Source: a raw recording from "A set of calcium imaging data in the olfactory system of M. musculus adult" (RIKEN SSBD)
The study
In vivo two-photon GCaMP imaging at several levels of the adult mouse olfactory system (sensory neurons, their axon terminals in glomeruli, mitral/tufted cells), comparing activity during nasal airflow and during odors at several dilutions.

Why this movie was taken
It is one of many trials, not chosen for what it shows, and may be uneventful. The mouse is tracheotomized, with artificial sniffing at one cycle per 0.6 s (inferred). The indicator is GCaMP3 (brighter when calcium rises) in mitral/tufted cells, inferred to be dendrites in glomeruli. Odor: valeraldehyde 1:100 (inferred from a file label) for 12 s; onset at about 55 s is inferred, not recorded. Both panels show the same 286 x 24 µm strip, 0.66 µm per pixel. Top: fluorescence in gray, lightly smoothed. Bottom: dF/F against the mean of 48-53 s, blurred: black no change, red +30%, yellow +80%, white +150% or more, blue -25%, cyan -50%. Frames are 0.096 s apart, each the mean of 3 scans, covering 48.0 to 75.9 s of an 81 s recording. No motion or bleaching correction; detector offset is not subtracted. No breathing trace; glomerular borders are not marked.

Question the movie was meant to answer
Does fluorescence in this strip change around the odor period or with the sniff cycle, and if so where, when and in which direction?

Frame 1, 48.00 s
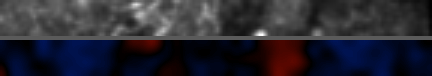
The strip probably crosses several glomeruli of the olfactory bulb, where mitral and tufted cells spread their apical dendritic tufts. Each glomerulus collects axons from sensory neurons sharing one odorant receptor. Their glutamate depolarizes the tufts, and calcium enters through voltage-gated channels and NMDA receptors, brightening GCaMP3; periglomerular and short-axon cells restrain this drive. In other work, sensory neurons also respond to airflow itself, so artificial sniffing can pace the bulb without odor [PMC13116878]. The experiment asks whether valeraldehyde, expected near 55 s, adds to, suppresses or retimes that activity.

Before odor, the dendrites are already unevenly active. One compact neuropil patch, roughly 30 µm wide and flanked by darker, sparsely labelled gaps, sits about 10% above its own 48–53 s mean, and a smaller spot among the bright, tangled processes is also raised. Much of the remaining neuropil lies slightly below its mean. Because the raised patch matches a structural unit, its dendrites are probably sharing a common input, perhaps an airflow-driven or spontaneous burst. The tangled processes are bright at rest, which may reflect dense labelling or high expression rather than activity. A single frame cannot show sniff locking, and tissue movement could shift fluorescence at sharp edges.

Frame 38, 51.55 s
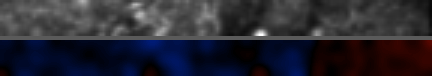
The territory beyond the patch's far gap already follows a weak rhythm before odor: its mitral/tufted dendrites rise and fall by about 4–5% roughly every 0.6 s, with small crests near 48.4, 49.0, 49.6, 50.8 and 51.4 s. This matches the inferred sniff cycle, so airflow through the nose is probably driving its sensory axons; in other work many glomeruli respond to clean artificial sniffs [PMC13116878]. The crests cover the territory, while the neighbouring patch does not share them, which makes tissue movement a less likely cause.

The compact patch behaves differently. Its dendrites stay raised by 10–20% until about 48.5 s, fall about 10% below their mean by 49.2 s, then hover near it. That drop is fast enough to be GCaMP3 decaying after a brief shared burst ended. The tangled processes and farther neuropil drift weakly without an obvious sniff rhythm. Each area therefore has partly independent spontaneous or airflow-driven input. Dips below a mean that includes bursts need not be inhibition.

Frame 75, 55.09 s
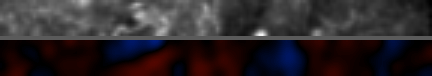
The dendrites of the compact patch fire two brief shared bursts shortly before the odor is expected. Their GCaMP3 signal rises about 15% across the patch at 53.85 s, is back at its mean by 54.3 s, rises again by about 10–13% at 54.43–54.7 s, and is slightly below the mean by 55.09 s. Both rises stop at the same dark gaps as the first burst, which strengthens the idea that this is one glomerulus with its own drive. The bursts are about one sniff apart, so airflow may have triggered the pair, but most earlier sniffs evoked none and it is not a fixed response to every sniff. In other work, external tufted cells burst spontaneously, and glutamate spillover and gap junctions synchronize tufts within a glomerulus; that could produce the same pattern.

The territory beyond the far gap keeps its weak rhythm of a few percent, with crests near 53.2, 53.75, 54.3 and 54.9 s. Elsewhere the neuropil only flickers, and the adjacent low and raised zones along the bright tangled processes could reflect slight tissue movement. No odor response is evident yet at 55.09 s, but the onset time is only inferred.

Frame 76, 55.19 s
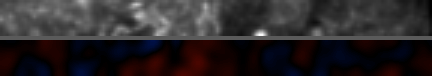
The mitral/tufted dendrites show no odor response yet: over this tenth of a second, the neuropil changes only by its usual weak flicker. The compact patch, slightly below its mean at 55.09 s, is now close to it, with a faint rise only along its margin at the dark gap. Unlike its earlier bursts, this does not fill the patch, so it is not another one. Such a quick recovery also suggests the preceding dip was mostly noise or slight movement, rather than lasting inhibition after the burst.

Beyond that gap, the territory goes from faintly raised to its mean, as it does between the crests of its weak sniff-period rhythm. The neuropil beside the bright tangled processes stays weakly raised, but no more than before.

Even if valeraldehyde arrived at 55 s, delivery, receptor transduction and the slow indicator could delay a visible response, so this quiet does not indicate insensitivity.

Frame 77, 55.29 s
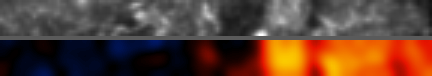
The mitral/tufted dendrites of the compact patch and of the territory beyond its far gap are strongly activated together, probably by the first valeraldehyde-driven volley. Within a tenth of a second, GCaMP3 goes from near its mean to roughly 80% above it in the patch and about 50–70% across much of the neighbouring territory, several times larger than the earlier bursts. Such a steep rise suggests dense, synchronized firing: sensory axons probably release glutamate nearly together, and external tufted cells may amplify it.

The rest of the neuropil stays within its flicker, so its slight dips are not evidence of lateral inhibition. This selectivity fits glomeruli with differently tuned receptors. The sharp edge at the unchanged dark gap, with stable structures elsewhere, argues against stray light or whole-field movement. The weaker rise in the narrow gap between the active territories may be fine dendrites or out-of-focus light. The timing fits the inferred onset, but a large airflow-driven volley is not yet excluded.

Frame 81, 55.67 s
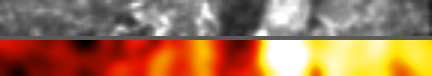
The odor-timed response now spreads in a second, later wave. The compact patch and the territory beyond its far gap climb steeply until about 55.48 s. The territory then levels near 100% or more, as if its first volley has ended and slow GCaMP3 holds the signal. The patch exceeds the 150% ceiling, so its peak is hidden.

As that rise slows, dendrites across the wide dark gap begin to brighten, reaching roughly 50–65% along the bright processes by 55.67 s, with a weaker rise in the farther neuropil. The gap itself stays lower, which argues against glow from the patch, and the processes brighten in place, so movement is unlikely. Less sensitive receptors probably drive these glomeruli later, within less than one 0.6 s sniff; lateral excitation is possible, and the faintest rise may be out-of-focus neuropil.

My last note's selectivity was therefore partly a difference in latency and strength. Later sniffs must show whether valeraldehyde sustains it.

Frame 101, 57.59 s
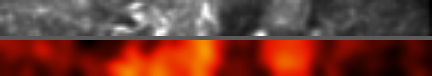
The mitral/tufted dendrites now answer each sniff with a volley, and the first-responding areas lose strength with every cycle although the odor is expected to continue. The territory beyond the far gap repeats its full response of about 125% at 55.96 s, then crests at about 90% at 56.54 s and 50% at 57.21 s, with deepening troughs between, and is near 10% at 57.59 s. The compact patch stays near or above 150% until about 56.6 s, drops to 80% at 57.01 s, rebounds to nearly 100% at 57.21 s and falls to about 40% by 57.59 s. Receptor adaptation, presynaptic inhibition of the sensory axons and periglomerular inhibition could all contribute; a falling odor concentration cannot be excluded. In other work, habituation of glomerular responses to a long odor was mostly peripheral [PMC4585128].

The bright tangled processes are paced too, but crest about 0.2–0.3 s later, at 56.25, 56.82 and 57.40 s, and build up to 60–80% before slowly declining. The farther neuropil crests with them at about 20%. Its opposite timing to the territory is therefore a repeated longer latency within the sniff, although shaping by inhibition is possible. Dimming that differs by territory, with structures staying in place, argues against focus drift or bleaching.

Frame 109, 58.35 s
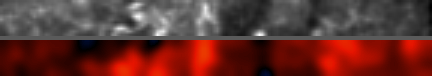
Each glomerular territory keeps its own latency within the sniff, and the early ones go on weakening. The territory beyond the far gap crests at about 35% at 57.78 s, falls to about 5% by 58.17 s, then rises to only about 25% at 58.35 s. After 125, 90 and 50% on the preceding sniffs, this is a steady decline with each cycle. The compact patch also gives one more volley, from about 30 to 40% at 57.78 s, then drops to about 10%, so its drive is fading as well.

The bright tangled processes instead crest near 55–60% at 58.07 s, about 0.3 s after the territory, and drop to about 30% by 58.35 s. The farther neuropil follows the same later phase at about 20%. Less sensitive inputs probably explain the delay, although inhibition could shape it; in other work, onset latency is set mainly by the glomerulus and spans about 150 ms among neighbours [PMC6397951]. Slight movement could contribute, especially to the dip at the small bright spot beside the patch.

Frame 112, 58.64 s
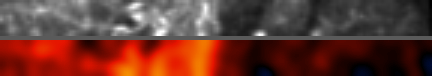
The mitral/tufted dendrites repeat their staggered sequence: the early territory beyond the far gap falls silent, then the late group across the wide gap is driven again. The territory's GCaMP3 signal fades from nearly 30% to near baseline by 58.64 s, so its latest volley was brief. The bright processes barely change until 58.45 s, then climb to about 50–65%, and the farther neuropil rises with them from about 10% to 20–35%.

The late group is high again about 0.57 s after its 58.07 s peak, which strengthens sniff pacing with a longer latency, probably from less sensitive inputs. The territory dims before the late group rises, so the new volley cannot have started that decline; release of the late group from inhibition remains possible.

The compact patch stays weak, slipping from about 10% toward baseline. The territory's fast decay and these opposite changes could include slight breathing-linked tilt or focus shift, though the structures stay in place.

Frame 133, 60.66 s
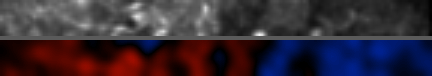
The early-responding mitral/tufted dendrites lose their odor drive, while the late group keeps firing a weakening volley on each sniff. The bright tangled processes and their neighbours crest at 59.22, 59.80 and about 60.4 s, averaging about 35, 30 and 23%, with troughs between, and are down to about 8% at 60.66 s as the latest volley decays. The farther neuropil crests at about 25, 20 and 12% close to the same times.

The territory beyond the far gap still answers each sniff about 0.2–0.3 s ahead of the late group, but its crests shrink to about 10% at 58.93 s, 5% at 59.60 s and 1% at 60.28 s, and the troughs between them sink to about 10% below the pre-odor mean. Its volleys therefore fade into suppression without stopping abruptly. The compact patch stays about 5–12% below its mean from 59.31 s.

Receptor adaptation and periglomerular or presynaptic inhibition could be cutting even airflow-driven and spontaneous input. The late group, which was driven less at first, loses less, as expected if adaptation grows with drive. Bursts included in the baseline or focus drift could also lower the signal slightly.

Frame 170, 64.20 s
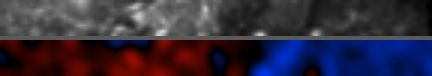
The early glomerular territories settle into sustained suppression, while the late group continues one modest volley per sniff. The compact patch deepens to about 15–20% below its pre-odor mean by 62 s and stays there; the territory beyond the far gap holds about 10–13% below. Even the weak airflow-paced rhythm that the territory showed before odor shrinks, from swings of about 4% to about 1%, so these dendrites are losing ordinary sniff drive as well as the odor response.

The bright tangled processes crest near 61.04, 61.62, 62.29, 62.86, 63.44 and 64.02 s, reaching about 16–22% on average and falling to about 2–7% between. The farther neuropil rises and falls with them. Valeraldehyde is therefore still reaching their sensory neurons with each sniff, and these inputs adapt less.

Brief bursts in the baseline could account for only a few percent of the patch's dip. Opposite signs argue against uniform bleaching, though a slow focus shift could add to the dimming. Adapted receptors, periglomerular and presynaptic inhibition, or after-burst hyperpolarization probably reduce resting, airflow-driven firing in the early territories.

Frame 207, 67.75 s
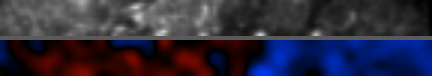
The late-responding mitral/tufted dendrites keep answering each sniff until about the expected odor end, with smaller and smaller volleys, while the early territories stay suppressed. The tangled processes crest at 64.59, 65.26, 65.84, 66.41, 67.08 and 67.66 s, declining from about 16 to 7% on average, and the troughs slip from near baseline to a few percent below it. The farther neuropil crests at almost the same times, from about 19% at 64.69 s to 11% at 66.99 s. The two areas therefore share one paced drive with similar latency, whether or not they are one glomerulus.

The decline comes before the expected odor end near 67 s, so adaptation or growing inhibition is likelier than odor removal.

The compact patch stays about 15–20% low and the territory beyond it about 10–15% low through 67.75 s, with no rebound or off-response. Suppression may outlast the odor, but slow clearance, the inferred timing or focus drift could also explain this.

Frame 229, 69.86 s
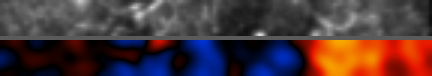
As the odor is expected to end, drive passes from the late group to the territory beyond the compact patch's far gap. The tangled processes give a last weak sniff volley at 67.66 s, then stop cycling and settle about 5% below their mean, 10–15% along some bright strands. The territory's mitral/tufted dendrites escape suppression in the opposite direction: near the gap they return briefly to baseline at 68.04 s, dip, then crest at about 27% at 68.62 s, 40% at 69.29 s and nearly 60% at 69.86 s. This is probably an off-response, beginning about 1 s after the expected odor end and growing with each sniff. In other work, mitral/tufted dendrites in the mouse bulb also respond to odor offset, perhaps through release from inhibition [PMC13066794].

Pre-odor airflow evoked only swings of about 4% here, so the same airflow input alone is insufficient; rebound from inhibition, or sensory neurons recovering from adaptation while residual valeraldehyde lingers, is likelier. The compact patch stays roughly 10–15% low, so the two early territories are probably separate glomeruli with independent recovery.

The curved processes brighten in place, which argues against movement there. Among the tangled processes, a straight strand becomes more visible as its neighbours dim; that fits lost odor drive, but a slight focus shift could contribute.

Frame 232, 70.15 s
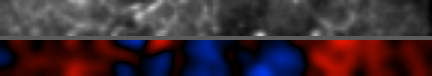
The mitral/tufted dendrites beyond the compact patch's far gap end their latest volley. Their GCaMP3 signal falls steadily across the territory, from about 60% near the gap at 69.86 s to roughly 15–30% at 70.15 s, and from about 35–40% to below 10% at the outer end. The signal is approaching the kind of trough seen near 69.5–69.6 s, one sniff earlier, so the cells probably fire discrete, sniff-paced volleys rather than holding a sustained off-response. The drop is fast for GCaMP3, but if the signal is returning to this territory's earlier floor about 10–15% below its mean, losing roughly half of it in 0.3 s is plausible.

As this territory dims, the farther neuropil rises weakly from flicker to about 8%, locally more. This recalls its later phase during odor, though one small rise could be noise or slight movement. The compact patch stays roughly 10–15% low, so its suppression continues while its neighbour fires.

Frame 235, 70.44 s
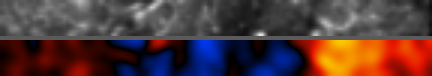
The mitral/tufted dendrites beyond the compact patch's far gap fire another strong volley, so their probable off-response continues as repeated, sniff-paced drive. Their GCaMP3 signal bottoms at about 15–20% near the gap at 70.24 s, then climbs to roughly 40% at 70.34 s and 65–70% at 70.44 s. That is already about as high as at 69.86 s, some 0.6 s earlier, so the volleys show no clear weakening. The rise starts about 25 inferred sniffs after the first odor volley, which fits the same sniff phase, though no breathing trace confirms it.

The outer end rises less, from about 5% to 30–40%, but in step with the rest. It may be a weaker part of this glomerulus or a separate neighbour with the same timing. The compact patch stays about 10–15% low, so its suppression persists. The farther neuropil only fades slightly, within its flicker, so alternation with the territory remains unproven.

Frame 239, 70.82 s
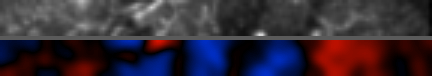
The mitral/tufted dendrites beyond the compact patch's far gap stop firing their latest volley, and calcium clears before another begins. Their GCaMP3 signal stays near its peak at 70.53 s, then falls smoothly from about 60–65% near the gap to roughly 20% by 70.82 s. The outer end falls with it, from about 30–40% to near baseline, so both parts probably share one sniff-paced drive, though this does not show that they are one glomerulus. The rise took about 0.2 s and the fall is slower, as expected when a short synchronized burst is followed by calcium extrusion and indicator decay. The signal is back near its 70.24 s trough about 0.58 s later, which supports roughly one volley per sniff.

The compact patch stays about 10–15% low, with at most a ripple of a few percent as its neighbour cycles; glow from the bright territory could account for that. The farther neuropil does not rise as the territory dims this time; it fades slightly within its flicker, weakening the alternation I suggested at 70.15 s.

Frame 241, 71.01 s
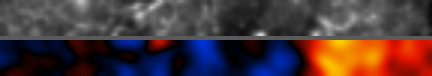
The mitral/tufted dendrites beyond the compact patch's far gap are driven by another volley, keeping the one-per-sniff rhythm. Their GCaMP3 signal climbs from about 20% near the gap to roughly 40% at 70.91 s and 65–75% at 71.01 s, about 0.57 s after the matching point of the previous volley. The curved processes brighten in place, so this is calcium entry rather than movement.

Repeated volleys of similar size favour renewed sensory input on each sniff over a single rebound from inhibition, which would probably fade. Sensory neurons recovering from adaptation as residual valeraldehyde thins could provide it, but the odor's actual end is not recorded. Release from inhibition that lets the ordinary airflow input through more strongly would also give one volley per sniff.

The outer end rises less, from near baseline to about 25–35%, again in step with the rest. The compact patch stays about 10–15% low, and the farther neuropil only flickers, so this drive remains local.

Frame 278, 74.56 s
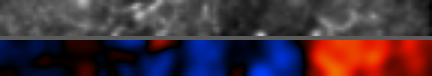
The mitral/tufted dendrites beyond the compact patch's far gap fire one volley on every sniff, more than 7 s after the expected odor end. Near the gap the crests grow from about 60–65% just after 71.01 s to 68% at 71.69 s and about 75% at 72.26 s, hold near 68% at 72.93 and 73.51 s, and ease to about 62% at 74.08 s. Between them the signal falls to about 20–35%, so calcium is partly cleared on each cycle. At 74.56 s the next volley is already rising. The drive therefore peaks about 4–5 s after the off-response began and then weakens slightly, perhaps through adaptation, waning residual odor, or fading release from inhibition.

The outer end follows each volley at about half the size. The farther neuropil swells slowly to about 10% near 71.6 s and falls slightly below its mean by 72.8 s, without the steady sniff rhythm it had during odor; the tangled processes stay about 5% low and do not join. The compact patch stays about 10–15% low with only a ripple of a few percent, so its suppression, or a slow focus change, persists without recovery.

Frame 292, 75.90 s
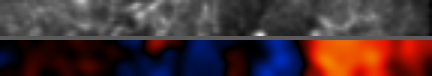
The mitral/tufted dendrites beyond the compact patch's far gap are still firing one volley per sniff as the movie ends, almost 9 s after the expected odor end. Their GCaMP3 signal crests at about 60% near the gap at 74.66 s, falls to about 25% at 75.04 s, returns to 57% at 75.33 s, drops to 20% at 75.62 s and is climbing through about 50% at 75.90 s. The outer end follows at about half the size, with no clear delay. The crests are about a fifth below the strongest one near 72.3 s, so the response is fading slowly.

Such steady pacing favours repeated sensory input over a single rebound. These volleys arrive at almost the same point of the inferred cycle as the odor volleys did, roughly 0.13 s earlier than the weak airflow-paced crests before odor. That is compatible with residual valeraldehyde, but a stronger airflow-driven response could also peak earlier, so a lasting gain in airflow drive remains possible.

The compact patch stays 10–15% low with only a slight ripple, and the other neuropil flickers near or a little below its mean, so suppression or slow focus drift there remains unresolved.

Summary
Olfactory sensory axons excite mitral/tufted dendrites within glomeruli, calcium entry brightens GCaMP3, and local interneurons limit the drive. Before odor, the territory beyond the compact patch's far gap followed the inferred sniff cycle weakly (about ±4%), and the patch fired brief bursts at 48.0–48.6, 53.85 and 54.5 s. At 55.29 s patch and territory were activated together, reaching over 150% and about 125%. The bright tangled processes and farther neuropil followed about 0.2 s later and more weakly.

All areas then fired one volley per sniff. The territory's crests shrank from about 125% at 55.96 s to 10% at 58.93 s; by about 62 s it and the patch were suppressed by 10–20%. The late group kept cycling, ever more weakly, until 67.66 s, then settled slightly below its mean. From 68.6 s, after the expected odor end, the territory fired growing volleys, up to about 75% near the gap at 72.3 s and still about 57% at 75.3 s. The patch stayed low.

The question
Yes, with limits. Fluorescence rises almost everywhere from 55.29 s, most in the patch and the territory, which then fall below baseline. The territory rises again from about 68 s; the patch does not.

Sniff-period cycling (about 0.60 s) is present in the territory before odor (weak), in all areas during odor, and in the territory alone, strongly, afterwards. The late group crests 0.2–0.3 s after the territory. Three other trials of this strip repeat the onset, lag, suppression and late volleys, and the pre-odor rhythm keeps the same timing relative to odor onset within about 0.02 s. That supports pacing by the sniffing apparatus. No breathing or valve trace and no blank trial were available, so odor causation rests on timing. Slow focus or odor-linked tissue shifts could contribute to the small decreases.

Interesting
1. The territory's late volleys outlast the expected odor by almost 9 s and far exceed its pre-odor rhythm. Offset responses in mitral/tufted dendrites are known, with release from inhibition proposed [PMC13066794]; residual valeraldehyde acting on recovering sensory neurons is an alternative. I am confident of the volleys, unsure of the cause. Recording odor concentration, breathing and sensory-axon calcium, with airflow stopped in some trials, would separate these.

2. The patch responds most strongly, then stays 10–20% low while its neighbour recovers. Four trials agree, so random drift is unlikely, but the small bright spot beside it also dims and partly recovers, so odor-linked movement is possible. Peripheral adaptation [PMC4585128] or local inhibition could explain it. A calcium-independent second label, blank trials and local GABA receptor blockers would test this.

3. The late group lags on each odor sniff and outlasts the early areas' excitation, so it reports odor duration better than they do. Its lag resembles glomerulus-specific latencies seen elsewhere [PMC6397951]. I am confident of the lag; less sensitive input is a guess. A dilution series should shorten the delay if sensitivity sets it; silencing the early glomerulus would test inhibition.

